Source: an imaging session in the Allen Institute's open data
# Inhibitory cells that come on when a mouse sits still, and fire between the pictures

Eighteen minutes into an hour of training, this mouse began to lose interest. It stopped licking for water and sat almost motionless while pictures went on flashing in front of it. Most inhibitory neurons in its primary visual cortex grew quiet whenever it was still. About one in eight did the opposite. These cells lay mostly within 160 µm of the brain's surface. While a picture kept repeating, they fired hardest when the screen was blank, in a burst a third of a second after the picture had gone. A fidget suppressed them, and when a drop of water roused the mouse they stayed down for about 20 seconds.

Meanwhile the inhibitory population went on reporting which picture was showing as well as when the mouse was working, and reported picture changes only somewhat less well. Behaviour altered which inhibitory cells were active and when in the flash cycle they fired. It left most of their first response to a new picture intact.

## The circuit and the experiment

Inhibitory neurons control how strongly and when the rest of the cortex responds. Other work divides them into families. Parvalbumin cells inhibit the bodies of excitatory neurons, somatostatin cells inhibit their dendrites, and VIP cells mainly inhibit other inhibitory cells. Neurogliaform cells, common in layer 1 at the top of the cortex, spread slow inhibition over the dendritic tufts where long-range input arrives.

In this three-month-old female, inhibitory neurons carried the calcium indicator jGCaMP8s regardless of family, so every assignment to a family below is a guess. A two-photon microscope followed 449 cell bodies, about 11 times a second, in eight planes stacked under one 400 µm square of cortex. The planes ran from 40 to 314 µm deep, roughly from layer 1 to the bottom of layer 2/3. Activity is given as percent fluorescence above each cell's baseline (ΔF/F), and differences as percentage points.

The mouse was at the stage of training that introduces natural pictures. One of eight pictures flashed for 0.25 s every 0.75 s, with grey in between, and licking when the picture changed earned water. In the first 18 minutes the mouse caught 53 of 68 changes, while licking at only 9% of comparable repeats. It then faded, rallied briefly at half an hour, and caught 1 of 151 changes in the last 28 minutes. The apparatus gave a free drop with each of the first five changes, and with the next change after every ten misses in a row.

The mouse stood on a wheel but never really ran: its fastest second, forwards or backwards, averaged under 5 cm/s. Movement here means fidgets that rocked the wheel, often together with licking.

## Movement raises most cells and suppresses a superficial minority

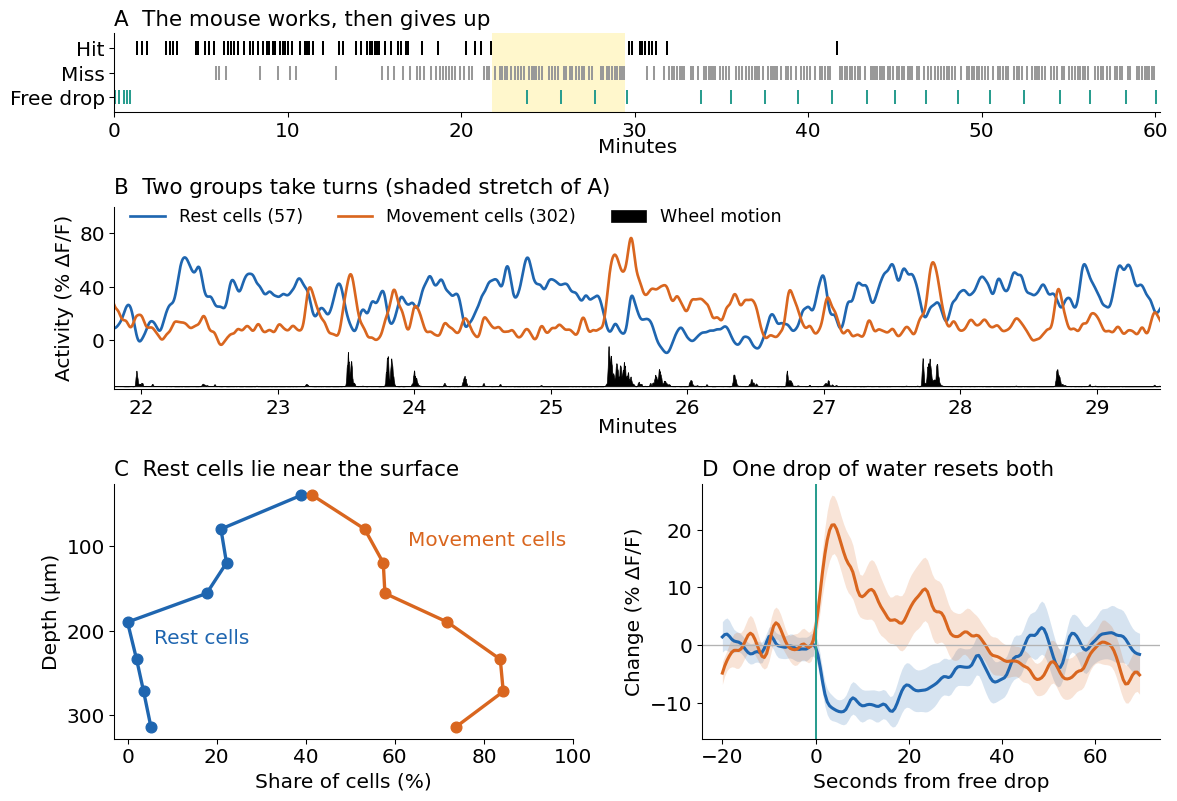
One to three seconds after the start of a fidget, 302 cells (67%) were reliably more active, by a median of 9.5 points. Another 57 (13%) were reliably less active, by 6.2 points. I call these movement cells and rest cells. The names mark the two ends of a continuous range, with 90 cells unassigned between them, so the exact counts depend on where the lines are drawn.

Depth sorted them strongly (panel C). Rest cells made up 39% of the cells at 40 µm and 24% across the upper four planes, but only 3% across the lower four. Movement cells rose from 53% in the upper four planes to 79% in the lower four.

The preference was a stable trait of each cell. Its strength during the working period predicted its strength afterwards, with a correlation of 0.78 across cells. All 57 rest cells also fell on fidgets without licking, and 50 fell after rewarded changes, which played no part in defining them. The fall belonged to the cell bodies: uncorrected fluorescence dropped in 48 of the 57, while the surrounding mesh of axons and dendrites, the neuropil, typically brightened.

Bugeon and colleagues (2022) identified inhibitory cells in this area by their gene expression. They found that one neurogliaform subtype and a putative layer 1 type of VIP cell are most active during rest. Types that favour rest tended to express inhibitory acetylcholine receptors, and types that favour running tended to express excitatory ones. A release of acetylcholine with each fidget could therefore push the two groups in opposite directions, and those two superficial types are my best candidates for the rest cells. One thing fits poorly. That study also found parvalbumin basket cells most active at rest, yet the deeper planes here, which should contain many, held almost no rest cells. A brief fidget may act differently from sustained running.

## In stillness, an echo follows the picture

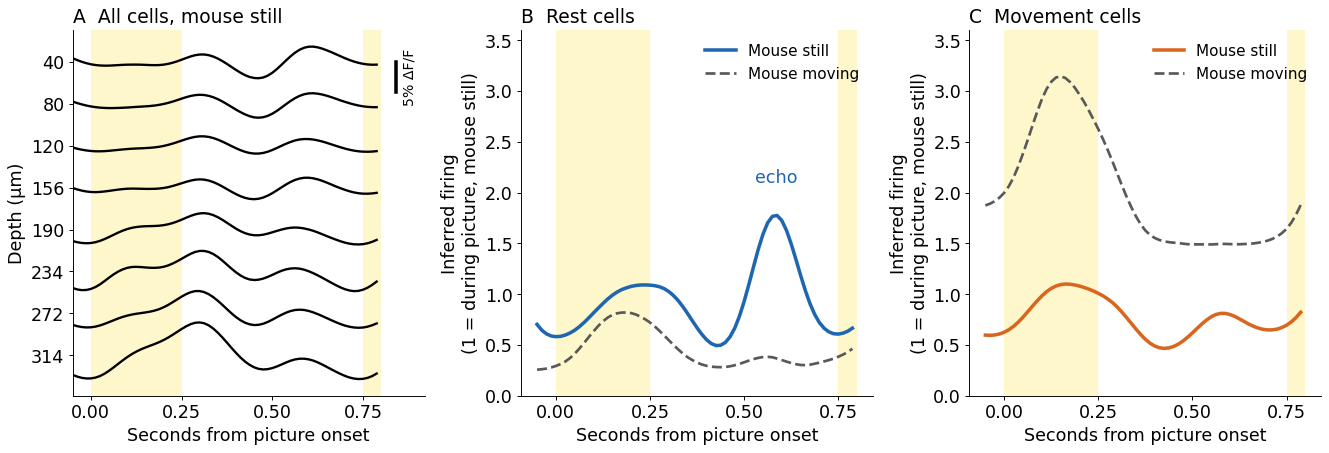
When the mouse was still, a repeated picture (yellow in the figure) set off a three-part sequence. Population activity peaked 0.30 s after picture onset, just after the picture vanished. It dipped at 0.46 s. Then, with nothing on the screen, it peaked again at about 0.59 s. This echo appeared in the average for each of the eight pictures and was reliable in 340 cells (76%).

For rest cells the echo was the main event of the cycle. Their firing, inferred from the calcium signal, was 1.9 times as high during the echo as during the picture, and 42 of the 57 fired more then. The rise from dip to echo averaged 5.5 points in rest cells and 1.9 in movement cells. Rest cells showed a rise on about two flashes in three. From flash to flash the echo waxed and waned across the whole depth together: its sizes at 40 and 272 µm correlated at 0.81.

Movement all but abolished it. In stillness, population firing rebounded to 2.5 times its level in the dip. During movement it did not rebound at all. Only 27 cells kept a reliable echo, against 265 for an equal number of still flashes. Rest cells kept most of their firing during the picture but lost more than half of it in the gap. Movement cells now fired 2.7 times as much during the picture, and rose by a similar factor in the gap. The echo went with stillness more than with giving up, since rest cells produced it nearly as strongly in still moments of the working period.

The neuropil also carried the echo, so weak echoes in single cells may be borrowed light. That cannot explain the strong superficial echo, because the neuropil echo was largest in the deep planes and the cell-body echo was largest at the top.

The two peaks lie 0.28 s apart, which would be one cycle of a rhythm near 3.5 Hz. Mouse visual cortex is known to produce 3 to 5 Hz oscillations after visual stimuli (Einstein and colleagues, 2017), and rhythms in this range have been tied to the loop between cortex and thalamus (Nestvogel and McCormick, 2022). The echo is probably one beat of such a rhythm: the end of the picture triggers a pause, and the circuit rebounds. The match is imperfect, because Einstein and colleagues saw their oscillation at both high and low arousal, and a delayed response to the picture's disappearance would look much the same.

The echo also differs from the ramp that VIP cells show between familiar pictures in well-trained mice, which climbs until the next picture arrives (Garrett and colleagues, 2020). The echo had subsided by then. Still, the interval never varied and no flash was omitted, so a learned expectation cannot be excluded.

## A drop of water rouses the mouse, and rest cells recover slowly

The free drops made a natural experiment, because the apparatus chose their timing. After 18 such drops, rest cells fell by 10.5 points from a starting level of 26%, measured 2 to 10 s later (first figure, panel D). They fell on 16 of the 18 occasions. They were still 9.8 points down at 10 to 20 s and had recovered by 40 to 60 s. Picture changes without a drop produced no such fall. Movement cells averaged about 16 points up, but their rise was reliable only for the first 10 s.

The drop probably acted by rousing the animal. The 11 drops it promptly licked lowered rest cells by about 14 points, while the other seven had no reliable effect. Renewed fidgeting probably prolonged the fall, since after 10 of the 18 drops the mouse moved or licked again 10 to 20 s later.

Recovery was slow even without further movement. After the working period, rest cells averaged 15% within 2 s of the last movement or lick, 21% after 4 to 8 s of stillness, and 32% after 16 to 32 s. Over the same span movement cells sank from 36% to 10%. Rest cells thus tracked how long the mouse had been still, up to about half a minute.

This timing was not fixed. While the mouse worked, rest cells were back at 25% within 2 to 4 s of a movement. Fidgets in that period also raised movement cells only half as much as later fidgets did (6.6 against 14.2 points), although the wheel moved more. My guess is that both groups follow the jump in arousal that comes with a movement, and that the jump is larger and slower to fade in an animal that has drifted off.

## A new picture recruits nine cells in ten, even when the mouse ignores it

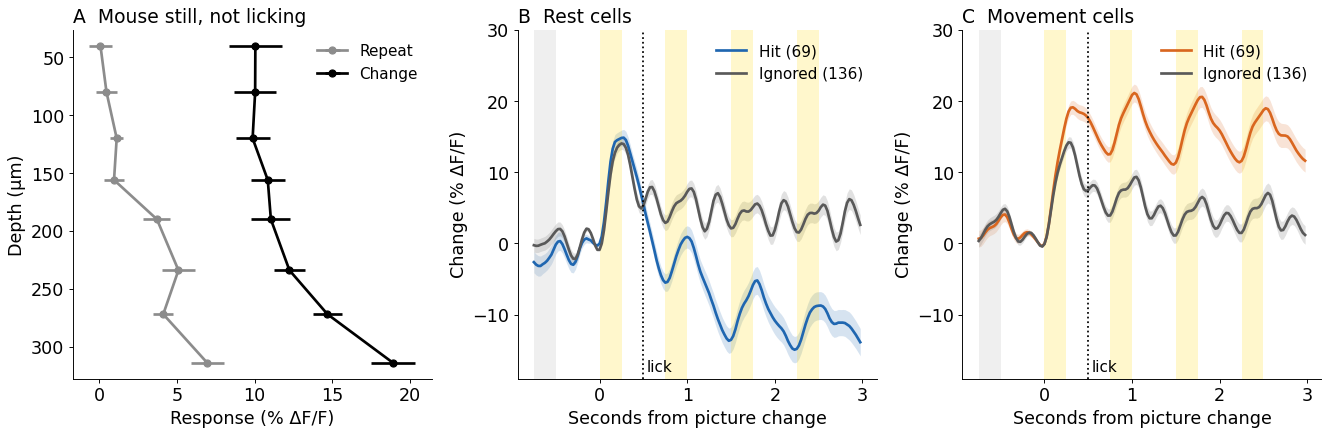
Changes that drew neither a lick nor a movement show the visual response free of the mouse's reaction. On 186 such occasions, 406 cells (90%) responded more to a picture when it was new than when it was repeating, and only one responded less. The average response was 12.8 points against 3.1. By the second flash it was already down to 3.9. Rest cells and movement cells responded about equally to the change, at 12.7 and 12.1 points, and rest cells fired harder to it than in their echo.

Repeats mainly drove the deeper cells. They raised the three deepest planes by 5.4 points and the top two by only 0.3, while a change added about 10 points at both levels (panel A). The fading echo hides part of the superficial response, however. In inferred firing, a change evoked 2.4 to 2.9 times the activity of a repeat in upper, middle and deep planes alike.

The first quarter second of the response was only modestly weaker once the mouse had given up. The population rose by 12.7 points on the 69 hits and by 11.4 on 136 changes ignored late in the session. Picture for picture, the gap was about 2 points, and inferred firing was about a fifth lower. Part of that may reflect the mouse starting to move on hits. The same cells responded in both cases, with a correlation of 0.89. A readout that learned to tell changes from repeats on hits was right about 90% of the time on other hits and on 81% of late flashes, where chance is 50%.

Picture identity survived too. In all, 411 cells (92%) distinguished among the pictures, and a readout built on the working period named the correct picture on 99% of still, repeated flashes in the last 28 minutes.

Hits and ignored changes parted widely afterwards (panels B and C). From 0.75 to 3 s after a hit, as the mouse drank, movement cells stayed 14 points up and rest cells dropped 7.6 points below their starting level. After an ignored change both groups stayed 2 to 4 points up, and the echo continued.

The likeliest source of the change response is adaptation. Inputs carrying the repeated picture weaken, a new picture arrives through rested ones, and inhibitory cells pool the result. That would require no attention. The mouse's failure to respond probably arose beyond this stage of vision, perhaps because it was no longer thirsty.

## The two groups part ways just before a lick

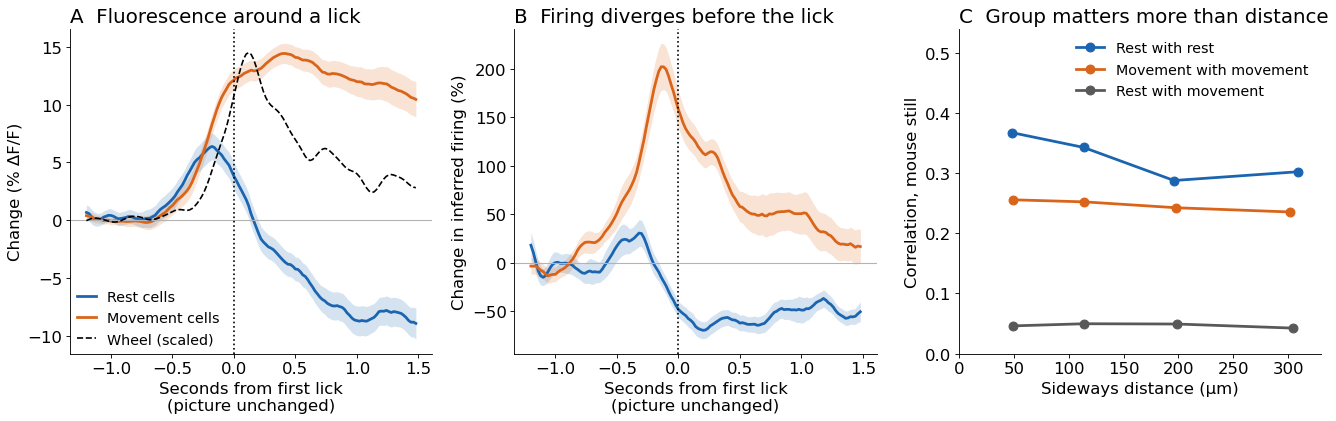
On 81 occasions the mouse began licking after a pause although the picture had not changed. In the 0.2 s before the tongue touched the spout, 362 cells (81%) were already above their usual fluorescence for that point in the flash cycle. Movement cells were halfway to their peak 0.22 s before the lick.

Rest cells, unexpectedly, rose as well. Their fluorescence peaked 6 points up, 0.17 s before the lick, against less than 2 points in matched still moments, and fell below baseline 0.14 s after it (panel A). Fluorescence lags behind firing, however. Their inferred firing dropped below baseline about 0.2 s before the lick, as the wheel began to move, and was down by a third in the last 0.1 s, when movement cells had nearly tripled theirs (panel B). The brake on rest cells therefore arrives with the start of the movement. Other inhibitory neurons or acetylcholine could supply it.

The brief rise in rest cells did not precede every action: before fidgets without licking, only movement cells rose. Two thirds of these licks came 0.3 to 0.65 s after a flash began, so the rise may partly be a strong response to the flash that tempted the mouse.

The early rise in movement cells need not reflect a decision. The body moved before the tongue arrived, and they led the wheel by only about 0.1 s, which is one imaging frame. Nor did rest cells forecast performance. In the stretches when the mouse was still responding, their activity before 68 hits and 38 misses was the same, at 21%. Movement cells were slightly quieter before hits (12% against 15%), but not reliably so.

## Cells fluctuate with their own group more than with their neighbours

The two groups remained distinct when the mouse was not moving. In still periods, with the average picture responses and slow drifts set aside, rest cells in the upper 190 µm correlated with one another at 0.32 and movement cells with one another at 0.25. Across groups the correlation was only 0.05.

Sideways distance mattered much less (last figure, panel C). Two rest cells correlated at 0.36 when within 75 µm of each other and at 0.31 when more than 250 µm apart. A rest cell and a nearby movement cell managed 0.05. All these pairs lay in different planes, which limits shared stray light. Over spans of several seconds, the two groups' averages did move weakly in opposition even in stillness, with a correlation of about −0.3. They look like two intermingled networks that arousal pushes in opposite directions. Whether they also inhibit each other is open, because input shared by both could hide it.

Picture preferences were only weakly ordered in space. Their similarity, as a correlation, fell from 0.10 for cells within 50 µm sideways to 0.05 beyond 300 µm. It fell more steeply with depth, from 0.13 between adjacent planes to 0.04 between planes at least 200 µm apart. The sideways trend may simply reflect the map of visual space, since neighbours see similar parts of each picture.

## What this adds up to

In this one mouse, inhibition in upper visual cortex had two arrangements. During movement, most cells were active, especially the deeper ones, and their firing peaked once per flash, with the picture. During stillness, a superficial minority became active and added a burst in the gap after it. A new picture recruited both groups whether or not the mouse went on to respond.

If the rest cells are neurogliaform cells, their echo would deliver slow inhibition to dendritic tufts about 0.15 s before the next flash. That could weaken long-range feedback in a resting animal while sparing input from the eyes. This is speculation: excitatory cells, pupil size and electrical rhythms were not measured here, and the identity of the rest cells remains to be established.

